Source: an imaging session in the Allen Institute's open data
# A still picture keeps visual cortex changing for ten seconds

A picture that does not move might be expected to fade from visual cortex. In this mouse it did not. When a striped pattern appeared and then simply stayed, one set of neurons answered within a fraction of a second and fell back. Another set, a quarter of all the cells, climbed for about ten seconds and stayed active until the pattern was replaced. Alongside this hand-over, two small teams of neurons pushed up and down in opposition, as two kinds of inhibitory cell would if each silenced the other. The mouse was barely doing its task, yet its legs showed that it noticed the changes.

## The circuit and the experiment

Primary visual cortex receives signals from the thalamus mainly in layer 4 and passes them to the layers above and below. Most of its neurons are excitatory, and many prefer edges of one orientation. An inhibitory minority sets how strongly they respond. Somatostatin (SST) cells inhibit excitatory cells, while vasoactive intestinal peptide (VIP) cells inhibit SST cells and are inhibited by them in return.

Here a five-month-old female mouse carried the calcium indicator jGCaMP8s, concentrated in cell bodies, in excitatory and inhibitory neurons alike. Eight planes, at nominal depths of 41 to 321 µm under a patch 400 µm wide, were imaged about 11 times a second for 75 minutes. They held 3,491 neurons once likely duplicates were set aside. Activity is given as ΔF/F, the fractional rise in a cell's fluorescence. Nothing in the recording labels a cell's type.

The mouse was at an early stage of learning to lick for water when a picture changes. For an hour a stationary grating filled the screen, switching between vertical and horizontal 350 times with no blank in between. Each grating stayed for a median of 8.6 s. There were two vertical versions (0° and 180°) and two horizontal ones (90° and 270°). I take the members of each pair to differ in where their stripes fell. Five minutes of grey screen came before and after the task, and ten repeats of a 30-second film came last. The mouse ran for 85% of the task.

## 1. Onset cells hand the picture over to late cells

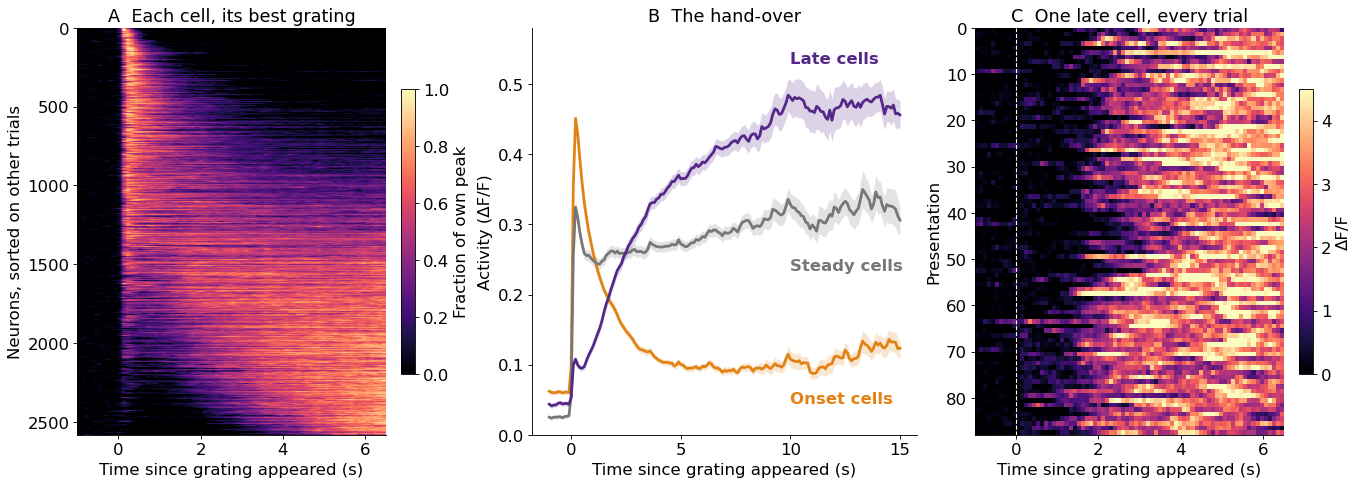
Gratings drove 76% of the neurons, against almost none when the stimulus times were shifted. Their time courses formed a continuum (panel A), which I divide in three. Onset cells, 33% of all neurons, responded at least twice as strongly in the first half second as they did around five seconds. Late cells, 24%, did the reverse. Steady cells, 19%, lay between. For a given grating, timing was repeatable: 88% of late cells and 92% of onset cells kept their class in a separate half of the trials. It was not wholly a trait of the cell, since among late cells that answered both horizontal gratings only about 40% were late for both.

Onset cells peaked at 0.45 ΔF/F after 0.2 s and were down to 0.10 by five seconds. Late cells rose from 0.05 to 0.13 at one second, 0.37 at five and about 0.45 at ten, where they levelled off (panel B). The median late cell took about 2 s to get halfway to its five-second level. Of the 5% of neurons most active at a grating's onset, only 19–33% were still in the top 5% five seconds later. The same comparison between two sets of late responses gave 72–85%.

The average over all neurons hid this exchange. After a brief peak of 0.18 it was 0.096 at two seconds, 0.096 at five and 0.11 at ten, compared with about 0.065 on the grey screen. The identity of the active cells, however, gave the age of the picture: over the first 6.5 s it predicted elapsed time with a median error of 0.46 s, against 1.5 s for a constant guess.

Two of the strongest late cells, both at 117 µm and about 190 µm apart, behaved almost like delayed switches. Each stayed nearly quiet when the 270° grating appeared, switched on about two seconds later, and reached a ΔF/F of about 3. Each did so on all 88 presentations examined and hardly responded late to the other three gratings (panel C shows one).

The climb is not simply a slow indicator, because late cells lost half their signal within 0.25 s of the next change. It was absent from the surrounding neuropil, the mesh of axons and dendrites. It reached the same height whether the mouse braked at the change or ran through it (0.38 and 0.40), although it was lower when she stayed slow (0.26). The indicator may still exaggerate it. Between one and five seconds fluorescence roughly tripled, while inferred firing grew 1.6-fold, adding only about 15% more by ten seconds.

Other work has found that about as many cells in mouse visual cortex gain as lose responsiveness after a rise in contrast, depending on the balance of inhibition each receives (Heintz et al., 2022, Nature Communications). A similar slow release from inhibition is one candidate here. It would have to act on top of a precise visual input, since late cells remained very selective. The climb could also be inherited from the retina or thalamus as they adapt to the fixed stripes.

## 2. Two small teams of neurons sit on a seesaw

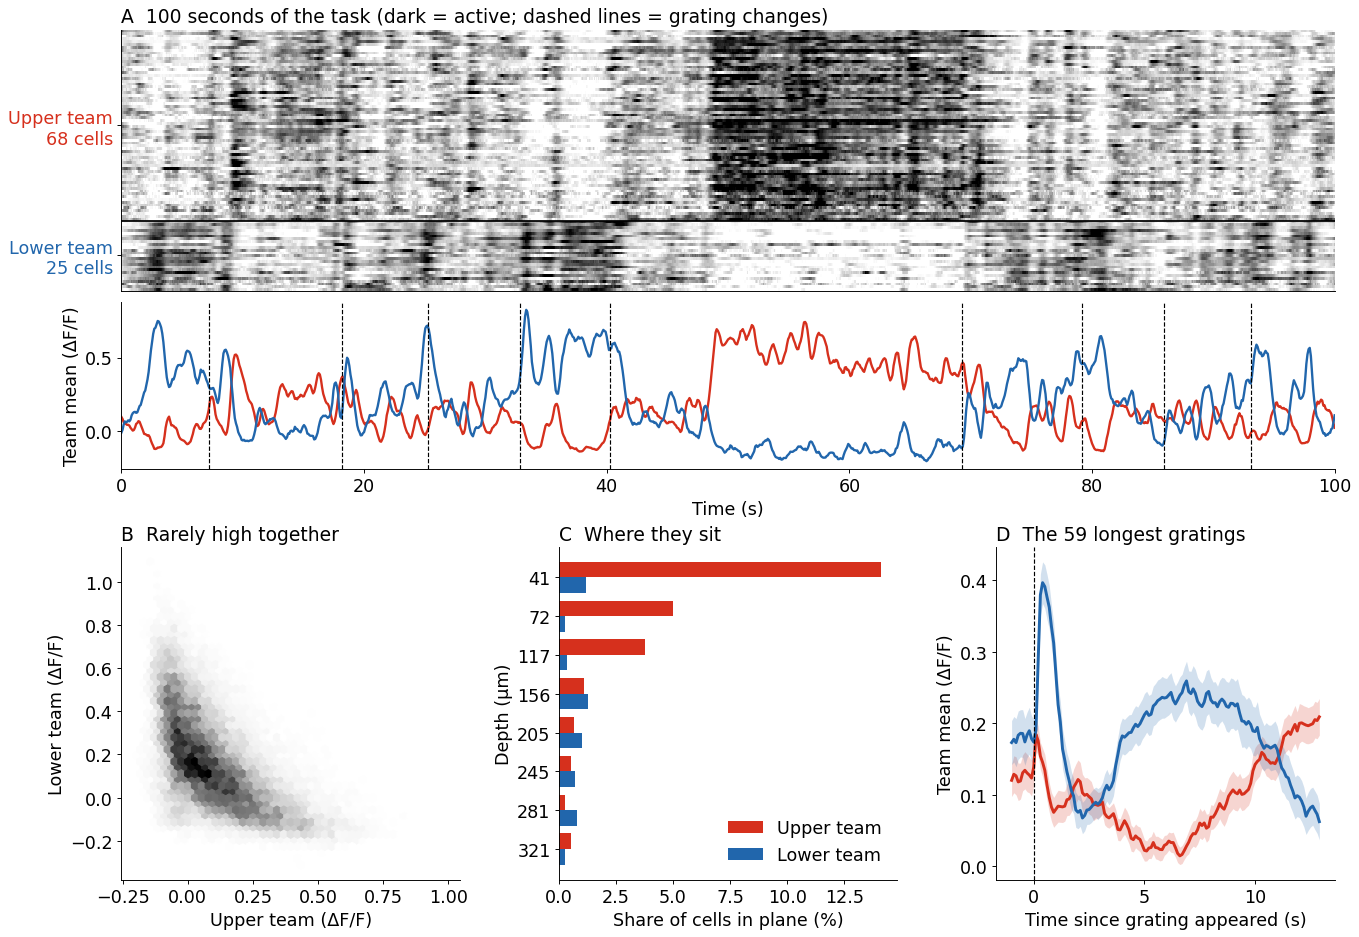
The most unusual neurons belonged to two tightly coordinated groups scattered across the field. An upper team of 68 cells lay mostly near the surface, with 76% at 117 µm or shallower, against 29% of all neurons. Their cell bodies were 16% smaller in area than others in the same plane. A lower team of 25 cells was spread through the depths much like neurons in general, which put most of it at 156 µm or deeper. Both fluctuated continuously, whereas most neurons fired in sparse bursts.

When one team rose, the other fell. After allowing for the average effects of gratings, running, licking and water, the two team averages correlated at −0.60. Time-shifted copies never exceeded about 0.09 in either direction. Cells within a team correlated at about +0.38, against +0.02 for a typical pair of neurons, and 99% of pairs drawn from opposite teams correlated negatively. Both teams were in the top quarter of their range together for 0.7% of the time, where independence would give 6.3%.

The balance moved through intermediate values and did not snap between two fixed states (panel B). Most swings lasted about a second. The longest, included in panel A, began in the middle of an unchanging grating and held the upper team high for 23 s.

The opposition needed no picture. It was present on the grey screen before the task (−0.46) and after it (−0.42), and during the film (−0.45), which played no part in choosing the teams. During the task it was stronger when the mouse ran (−0.70) than when she stood still (−0.42). Brain movement or background light is an unlikely cause. Slow drift aside, the cells' raw fluorescence was just as opposed (−0.61), while the neuropil around the two teams rose and fell together (+0.88).

The rest of the circuit rose and fell with the upper team. For the same grating, the same time since its onset and similar running speed, other neurons in the top four planes averaged 0.088 when the upper team dominated and 0.055 when the lower team did. The difference was smaller at 205–281 µm (0.154 and 0.131) and vanished in the deepest plane (0.089 and 0.087). The upper team did not measurably lead its neighbours, so it could be responding to them as well as driving them.

My guess is that the upper team is largely VIP cells and the lower team SST cells. Those types are known to inhibit each other, with VIP cells favouring weak stimuli and SST cells strong ones (Millman et al., 2020, eLife). The guess fits the upper team's small, shallow cell bodies and the extra activity around it when it wins. It also fits the lower team's appetite for pictures: it averaged 0.01–0.04 on grey, 0.17 under gratings and 0.29 in the film, while the upper team stayed near 0.1 throughout. VIP cells are usually more active during running, and so was the upper team. It averaged about zero when the mouse stood still and 0.12 when she ran, almost regardless of how fast. Still, a shared input that pushes the teams in opposite directions would also produce a seesaw.

## 3. The seesaw tips again when a grating lingers

Each change set off a slow sequence (panel D above). The lower team burst at about 0.4 s. The upper team rebounded near two seconds, which was also when the mouse sped up again. The lower team then regained control from about four to nine seconds, chiefly under horizontal stripes (0.29 at around five seconds, against 0.12 under vertical ones).

If the grating stayed longer, the balance reversed once more. Across the 59 gratings lasting over 13 s, the upper team rose from 0.03 at around five seconds to 0.19 at around twelve, while the lower team fell from 0.22 to 0.10. Licking tends to prolong trials, but it was not the cause. The upper team rose in 15 of the 17 long gratings with no lick in that time, while running speed held at 27 cm/s.

The rise began at about seven seconds, just when gratings started to be replaced, so it could signal that a change is due. In trained mice, VIP cells ramp up when an expected image is withheld (Garrett et al., 2020, eLife). Yet cortical ramps also occur in naive mice and can reflect simple recovery from the last stimulus (Huang et al., 2026, Science Advances). Since this mouse had hardly learned the task, I favour the plainer guess that the lower team, or its input, tires and lets its rival escape.

## 4. Horizontal stripes hold steady while vertical stripes jump

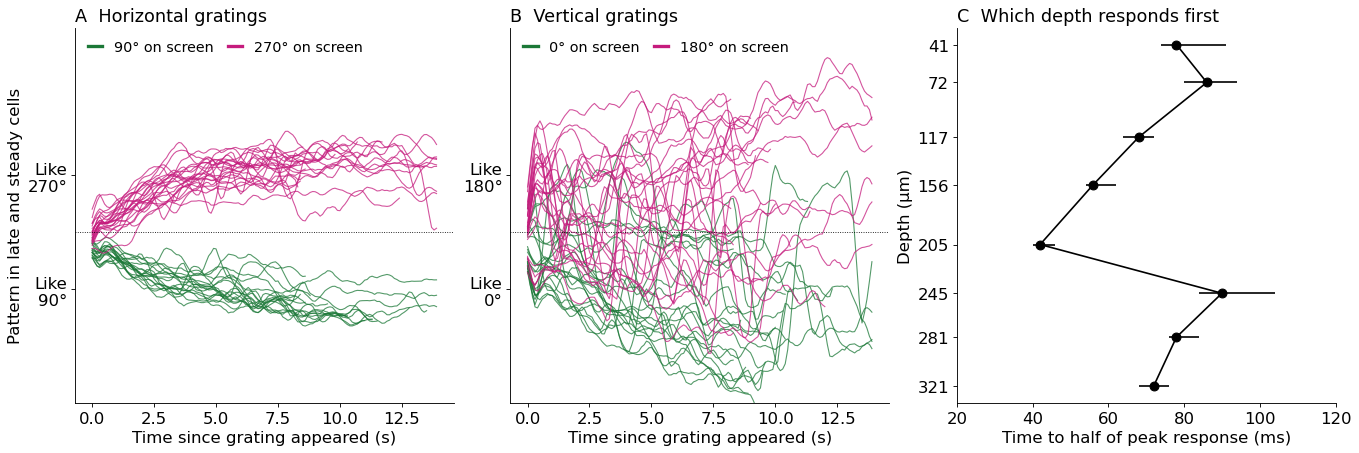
Late cells cared about more than orientation. Among those preferring a horizontal grating, the other horizontal grating evoked a median of only 4% of the preferred response. Five seconds after a change, the two horizontal gratings engaged almost unrelated populations (pattern correlation 0.16, against 0.97 for repeats of the same grating). The late signal therefore seems to preserve where the light and dark bars lie.

Vertical gratings looked less distinct: for cells preferring one, the other evoked 43% of the preferred response. Single presentations suggest why (each line in panels A and B). Under horizontal stripes, the population settled into the right pattern and stayed there. Under vertical stripes it lurched about, and from four seconds onward it spent 18% of the time closer to the pattern for the other vertical grating. That almost never happened with horizontal stripes. Abrupt reorganisations, in which the pattern lost most of its resemblance to that of 1.5 s earlier, occurred 130 times in 16 minutes of vertical stripes and 7 times in 14 minutes of horizontal ones. Onset cells burst at the jumps under vertical stripes, as if a new picture had arrived.

The probable cause is the eye. Head-fixed mice make rapid eye movements that are mainly horizontal (Meyer et al., 2020, Current Biology). A sideways shift moves vertical bars across a cell's receptive field but slides horizontal bars along themselves. Eye position was not available, so this is an inference. If it is right, much of what looks like unreliable cortex is a faithful report of a shifted retinal image. These jumps do not explain the seesaw, which was at least as strong under horizontal stripes (about −0.70).

## 5. The response starts in one plane, just above the slowest

Onset and steady cells at 205 µm reached half their peak response about 42 ms after a change (panel C above). The response followed at 56 ms in the plane at 156 µm, 68 ms at 117 µm and about 80–85 ms near the surface. The two deepest planes took 72–78 ms. Unexpectedly, the plane only 40 µm below the fastest was among the slowest, at 90 ms. About half of its lag came from a later start and half from a slower rise.

These times pool many changes that fell at different moments of the scan, and their absolute values are uncertain by a couple of tens of milliseconds. However, the planes at 205 and 156 µm were scanned simultaneously, as were those at 245 and 117 µm, so scanning order cannot account for the differences within those pairs.

The sequence resembles thalamic input arriving in layer 4 and spreading upward, although 205 µm is shallow for that layer. The two deepest planes also had cell bodies about 40% larger in area than the middle planes, as expected of layer 5. The nominal depths may therefore understate how far through the layers the recording reached. Late cells were commoner there, making up 35% of neurons in the two deepest planes against 18% in the top four. Among grating-driven cells alone, the shares were 40% and 26%.

## 6. The mouse noticed changes she did not report, and drinking quieted the cortex

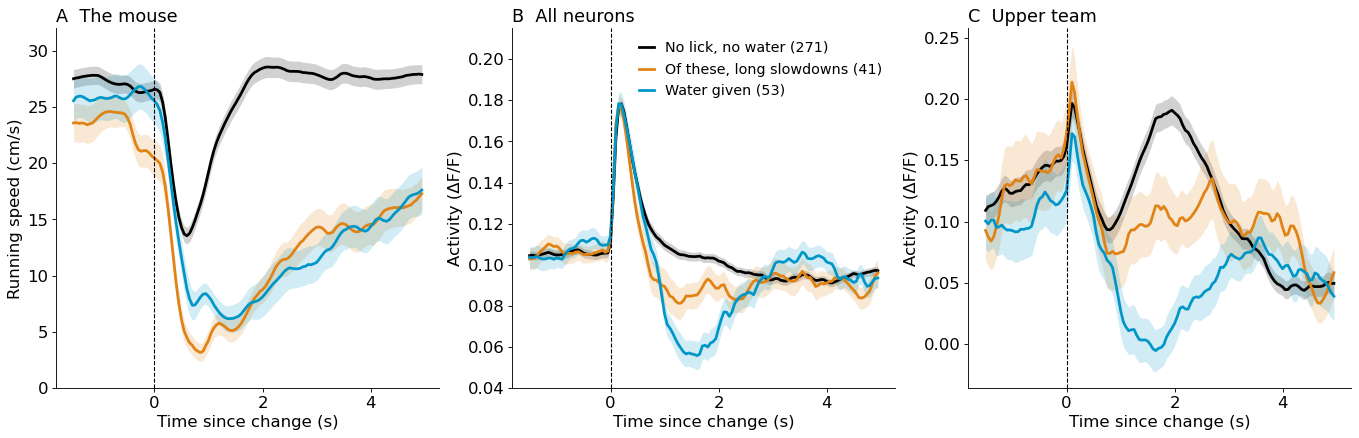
The mouse licked in time on only 25 of 322 scored changes, and 9 of those successes came in one stretch of under three minutes. She received free water on 28 further changes. By that score she was nearly oblivious.

Her running says otherwise. On 249 changes when she was running and neither licked nor got water, she slowed from 29 to 15 cm/s. Braking began at about 0.17 s and was deepest at 0.6 s. At sham changes, when the picture stayed the same, her speed barely moved (27 to 26 cm/s).

The cortex registered the changes too. Within 0.2 s its activity identified which of the four gratings had appeared on 92% of trials, where the alternation of vertical and horizontal alone would give 50%. Its first response was no larger before a successful lick than on comparable ignored changes (a rise of 0.061 against 0.065). What was missing seems to be the link from a noticed change to a lick, or the motivation to use it. The braking might be an innate orienting pause or an early learned response.

Water did alter the cortex. One to two seconds after rewarded changes, mean activity was 0.063, which is 40% below the 0.105 on ignored ones. The fall was the same for earned and free water and appeared at every depth. Thirty percent of neurons were significantly suppressed and 5% enhanced. The upper team was especially affected, at 0.01 instead of 0.16.

Slowing explains only part of this, because equally slow trials without water reached 0.087. Strongly and weakly driven cells lost a similar proportion of their activity, which suggests a drop in gain. If the upper team supports its neighbours, its silence could contribute, but the lower team did not surge, and the deepest cells were suppressed even though they ignored the seesaw. Reward, sustained licking and a possible narrowing of the eyes cannot be separated here.

## 7. The grey screen carries a faint trace, and few cells ignore everything

Apart from the seesaw, activity on the grey screen resembled the grating responses only weakly. Late cells that shared a preferred grating were slightly more correlated than those that did not, both before the task (0.023 against 0.016) and after it (0.019 against 0.009). Both gaps exceeded all 200 shuffles of the cells' preferences. For onset cells the gaps were only 0.002–0.003. Late cells with the same preference may thus share inputs or excite one another, which could help them build up slowly. That bias existed before the day's first grating.

The 24% of neurons that no grating drove were mostly waiting for a different picture: 88% of them responded repeatably to the film, as did 92% of all neurons. Only 104 cells, 3% of the total, passed neither test. Seventy of these lay in the top two planes. They were dimmer than the rest and produced about 0.6 calcium transients a minute, against 3.6 in grating-driven cells. Some may be poorly recorded, and neurons that never fired may have gone undetected.

## What this adds up to

In this one session, which neurons stood for a stationary picture depended strongly on how long it had been there. Onset cells announced it, late cells held it in fine detail, and a seesaw of 93 cells tracked how active the upper layers were. The timings, fractions and correlations are measurements from a single, mostly running mouse. The identity of the two teams, the role of eye movements and the source of the slow climb remain interpretations. The first is the easiest to test, because staining these same cells for VIP and somatostatin would confirm or refute it.

